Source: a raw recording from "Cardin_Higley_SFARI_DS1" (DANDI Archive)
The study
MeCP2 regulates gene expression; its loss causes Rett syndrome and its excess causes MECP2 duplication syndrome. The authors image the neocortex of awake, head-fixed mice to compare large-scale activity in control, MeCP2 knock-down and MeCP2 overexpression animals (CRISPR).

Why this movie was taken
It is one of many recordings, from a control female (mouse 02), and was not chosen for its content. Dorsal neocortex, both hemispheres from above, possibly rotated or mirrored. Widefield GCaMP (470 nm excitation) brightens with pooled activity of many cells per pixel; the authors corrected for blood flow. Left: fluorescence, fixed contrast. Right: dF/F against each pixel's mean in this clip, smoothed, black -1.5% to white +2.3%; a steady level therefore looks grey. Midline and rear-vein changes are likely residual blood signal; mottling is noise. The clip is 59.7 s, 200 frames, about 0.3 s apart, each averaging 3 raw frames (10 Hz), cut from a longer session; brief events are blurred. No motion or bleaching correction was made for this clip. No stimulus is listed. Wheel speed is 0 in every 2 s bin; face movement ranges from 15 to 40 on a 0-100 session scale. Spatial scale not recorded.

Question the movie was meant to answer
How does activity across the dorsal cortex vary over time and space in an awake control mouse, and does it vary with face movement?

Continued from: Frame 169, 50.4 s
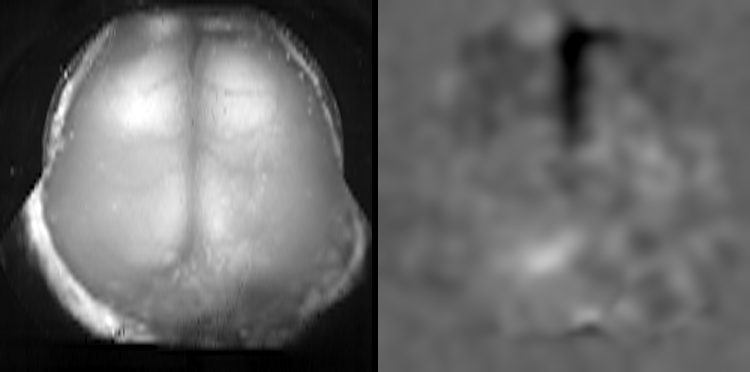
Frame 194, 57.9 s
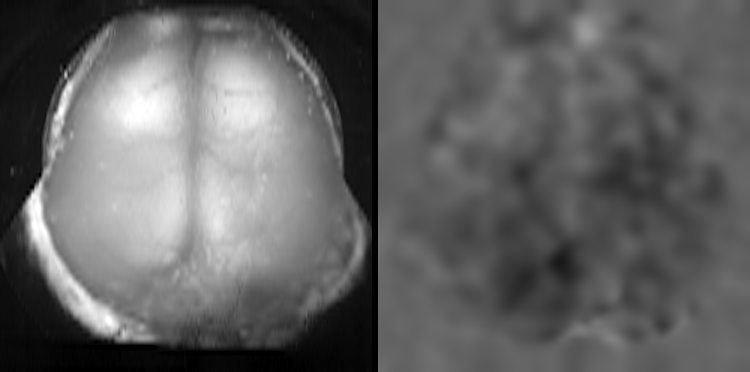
Frontolateral and medial posterior cortex move apart, then become active together. At 51.3 to 51.9 s, probable motor areas are low in both hemispheres while medial posterior cortex stays near average. By 54.0 s the pattern has reversed: central and posterior cortex is deeply low, more so in one hemisphere, and matching frontolateral patches are raised from 54.6 s, clearly so by 55.5 s. At 56.7 to 57.0 s the patches reach about 0.9% above average as probable somatosensory and parietal cortex joins them at about 0.5%; posterior cortex falls back by 57.6 s and most cortex is mildly low by 57.9 s.

Frontal neurons may receive thalamic or neuromodulatory drive before it reaches, or is restored to, the rest of the cortex. Similar frontal patches preceded the bursts at 21.0 and 25.2 s.

Face movement is low throughout, averaging 20 to 21 until 56 s and 25 at 56 to 58 s. The frontal activation therefore does not follow facial movement, unlike the posterior bursts, while the absence of any large posterior burst in these seconds fits that link. The patches lie away from the midline vessels, which favours calcium, although the rear-edge flare at 55.5 s suggests slight movement too.

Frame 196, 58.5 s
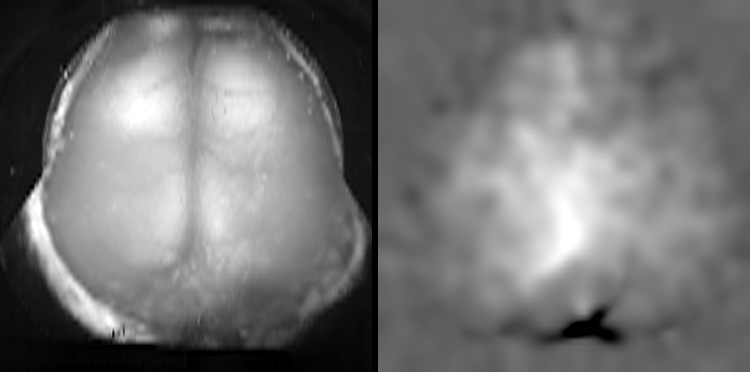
Central and medial posterior cortex fires a tenth large, synchronised burst, again from a broadly low state, and this one builds over two frames. By 58.2 s probable somatosensory, parietal and retrosplenial areas are moderately raised in both hemispheres while frontolateral cortex drops below average. By 58.5 s the rise is much stronger and reaches forward beside the midline, probably into medial motor cortex, while frontolateral cortex returns only to about average. Posterior circuits therefore lead here, perhaps through earlier thalamic drive, with association axons then recruiting medial frontal neurons; this weakens the frontal-first order I suggested at 57.9 s as a general rule.

The broad flanks favour pooled neuronal calcium, but the saturated core bends along the oblique sinus branch, so blood or movement probably inflates it. The rear edge is only faintly bright at 58.2 s and turns black at 58.5 s. Face movement averages 40 over 58 to 60 s, the highest of the clip, up from 25 in the 2 s before, so this burst also goes with facial movement and may share its arousal drive.

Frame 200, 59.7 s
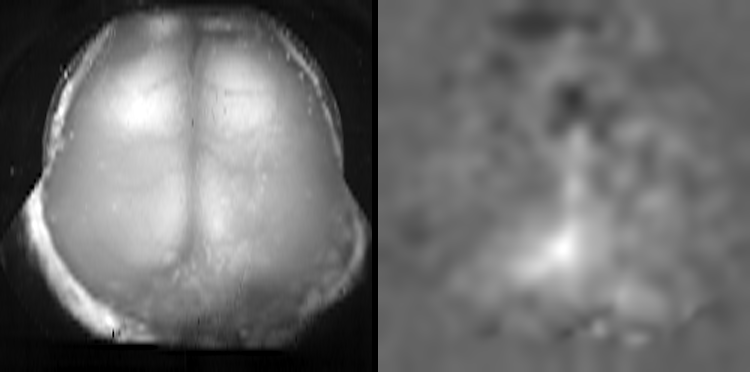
The tenth burst stays at its peak for two more frames, then declines, making it one of the most prolonged. Probable parietal and somatosensory cortex in both hemispheres stays raised from 58.5 to 59.1 s, while frontolateral cortex, probably motor areas, climbs steadily from near average to about 0.6% above it by 59.1 s. This posterior-to-frontal order suggests association axons or staggered thalamic drive. By 59.4 s posterior cortex has lost about a third of its rise, and by 59.7 s the lateral flanks are near average, so firing probably subsided soon after 59.1 s.

The rear edge flips between dark and bright while the flanks stay raised, so movement alone explains the broad rise poorly. The oblique core outlasts the flanks and follows the sinus branch, with a dark frontal midline again at 59.7 s, so it is probably largely blood signal.

The clip ends with recurrent bilateral bursts occurring without running. Every one falls in a 2 s period of raised face movement, so posterior cortical activity and facial movement go together here, although these averages cannot show which leads.

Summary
In dorsal neocortex, shared thalamic and neuromodulatory input, together with callosal and association axons, can make large neuronal populations in both hemispheres fire together; GCaMP reports their pooled calcium. This control cortex alternated between low states, regional shifts and ten bilateral bursts in which medial posterior cortex rose at least 1% (4.8-5.4, 9.3-9.9, 12.9-13.2, 21.0, 25.2, 32.7, 37.8, 39.0, 42.0-42.3 and 58.5-59.1 s), with smaller rises at 0.6, 28.8 and 48.0 s. Most centred on probable retrosplenial, parietal and medial visual areas and collapsed within about a second. Medial and lateral posterior cortex rose and peaked together within 0.3 s. The bursts at 39.0 and 58.5 s lasted longest, and those at 21.0 and 25.2 s covered the most cortex, partly because frontal cortex was already raised. Frontal and posterior cortex also moved apart, with a frontal trough at 8.4 s and opposite changes at 14.1-15.0, 18.9-20.7, 45.3 and 55.5 s. The broadest low, at 43.5 s, covered about three quarters of the cortex. The midline, sinus branches and rear edge often changed independently, so blood or slight movement probably inflated many midline peaks. The broad flanks are better evidence of neuronal activity.

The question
The movie answers both parts, the second at 2 s resolution. Activity varies in time and space: brief posterior bursts interrupt weaker fluctuations, and frontal and posterior areas need not change together (20.1, 55.5 s). Posterior activity varies with face movement. All ten bursts fall in the half of the 2 s periods with face values of 30 or more, and the posterior peak in each period correlates with its face value (r about 0.8, lateral cortex about as strongly). Frontolateral cortex shows no such relation (r about 0): its patches at 18-20 and 54-56 s coincide with values of 18 and 21. The match is not perfect, since values of 33 and 39 at 34-36 and 46-48 s accompany only weak rises. Wheel speed was zero, so running is not required. In three other control recordings posterior activity also rose with face movement overall, but running contributed; in stationary periods alone the relation ranged from weak (r 0.17, another recording of this mouse) to clear (r 0.6-0.7). Two-second averages cannot show which comes first, and one control clip cannot show any effect of MeCP2 dosage.

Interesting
1. *Posterior but not frontolateral activity follows the face.* In other mice, whisking without walking goes with activity of neurons common in retrosplenial, secondary visual and barrel cortex (PMC11136495), and cholinergic and noradrenergic axons across dorsal cortex become active at facial movements (PMC10238096). Such arousal drive or sensory feedback from the face could produce these bursts. Confidence is high for the association in this clip, low for the mechanism. Test: align the full-rate face video with the unaveraged frames, then block neuromodulatory or whisker input.

2. *Frontal patches before some bursts.* Matching frontolateral patches preceded the posterior rises at 21.0, 25.2 and 56.7 s, but at 58.2-59.1 s posterior cortex led. Separate inputs to the two networks could explain this. Confidence is moderate for the order, low for the mechanism. Posterior low states also preceded most bursts, but lows are so common that this is weak evidence of rebound. Test: compare the order over whole sessions and silence frontal cortex.

3. *Rear-edge flares before bursts.* Bright flares came within 0.6 s before the bursts at 9.3, 12.9, 21.0, 32.7, 39.0 and 42.0 s, more often than expected by chance, though many flares had no burst and the other bursts had no flare just before them. The brain outline barely shifts, so sideways movement is a poor explanation of the broad rises, but focus or blood changes remain possible: activity-independent GFP can change by about 1% when mice start running (PMC12119086). Confidence is moderate for the timing, low for the cause. Test: repeat in GFP mice with face and body video.

